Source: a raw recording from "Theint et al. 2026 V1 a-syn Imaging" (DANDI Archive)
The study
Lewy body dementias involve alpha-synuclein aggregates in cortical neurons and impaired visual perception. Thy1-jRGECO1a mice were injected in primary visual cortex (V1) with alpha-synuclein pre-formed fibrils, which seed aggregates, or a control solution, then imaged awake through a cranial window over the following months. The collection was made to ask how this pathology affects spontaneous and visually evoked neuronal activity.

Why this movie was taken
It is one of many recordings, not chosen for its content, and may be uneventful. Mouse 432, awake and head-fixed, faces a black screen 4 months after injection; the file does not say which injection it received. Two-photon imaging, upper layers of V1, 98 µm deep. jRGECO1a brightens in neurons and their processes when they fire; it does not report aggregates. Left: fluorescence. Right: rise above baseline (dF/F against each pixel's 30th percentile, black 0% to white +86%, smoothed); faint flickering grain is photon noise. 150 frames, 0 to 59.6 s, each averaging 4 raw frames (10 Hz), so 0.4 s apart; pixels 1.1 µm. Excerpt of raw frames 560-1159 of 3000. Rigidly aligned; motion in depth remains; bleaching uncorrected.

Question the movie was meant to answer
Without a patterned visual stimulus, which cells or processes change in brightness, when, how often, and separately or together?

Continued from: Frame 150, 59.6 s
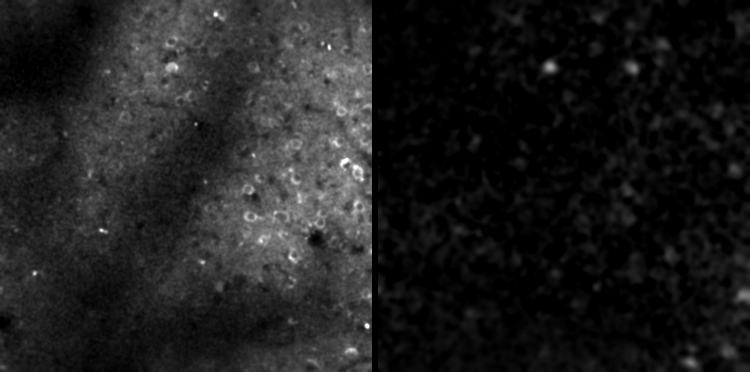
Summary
Excitatory neurons in upper V1 stay active without patterned input, probably driven by recurrent circuits and by arousal or movement. Spikes admit calcium, which brightens jRGECO1a, and the signal fades within a frame or two as calcium is cleared; in this mouse line it halves in about 0.11-0.18 s [PMC6181368]. Here most neurons stayed near baseline while small, changing sets fired in brief bouts. The neuron beside the central shadow fired repeatedly, at 7.6-8.8, 35.6, 40.8, 49.2, 50.4, 52.4 and 55.2 s (probably the same cell). The cell below the dense patch recurred most, at 3.6, 5.2-6.8, 10.8-12.0, 13.6, 15.6, 20.4, 24.8, 39.6 and 46.8 s. The cell just above the patch was raised almost continuously from 25.6 to 30.4 s and again in bursts at 32.0-33.2 s. Several separated cells rose close together at 6.0, 10.8, 25.6-26.8, 30.4, 33.6, 36.8, 46.0-46.8, 53.6 and 56.0 s, often in staggered order. Neuropil rose briefly across the field, most at 5.2, 25.2-26.4, 53.6 and 55.6-56.4 s, and was lowest at 34.4 s. Static puncta did not follow these swings and resting cells stayed in place, so calcium explains them better than movement in depth.

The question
The movie answers most of this. Scattered somata and a few thin processes brighten, usually for one or two frames (under about 1 s), and many recur within the minute. Separate activity is best supported at 7.6-8.8, 24.8, 40.8 and 49.2 s, when single cells rise strongly against low neuropil. Activity is also partly shared: more cells coincide than when each cell's trace is shifted in time at random, and the count of active cells rises with neuropil. The 53.6 s event is the clearest, with about a dozen cells starting in one frame; 25.2-26.8 and 55.6-56.4 s are staggered, with neuropil leading. At 33.6 s cells coincide while neuropil is low, so population and neuropil rises do not always go together. What drives the shared part is not recorded. Exact spike rates are out of reach at 0.4 s per frame. One mouse with unknown injection cannot show an effect of alpha-synuclein.

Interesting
First, the cell above the dense patch stayed raised far longer than its neighbours (25.6-30.4 s, then bursts to 33.2 s). Its quick falls between the later bursts argue against generally slow calcium clearance, so sustained input or high excitability is more likely. I am confident of the elevation, less so of its cause. Targeted patch recording with imaging would measure its spiking, and later aggregate staining could test a link to pathology.

Second, neuropil jumped within one frame at 25.2 and 55.6 s, before the strongest somata peaked, after dim moments at 24.4 and 54.8 s. This could reflect incoming axonal or subthreshold dendritic drive, network down-to-up transitions or arousal. Confidence is low, because other dim moments, such as 34.4 s, led to no strong group. Faster imaging with pupil and running records would test the order and its trigger.

Third, neuropil rose more in the sparse patch than the dense one at 40.8 and 48.0 s without a matching set of strong cells. Local axonal or dendritic input is possible. Confidence is low. Imaging labelled long-range axons with a static second fluorophore would test it and rule out small movements.

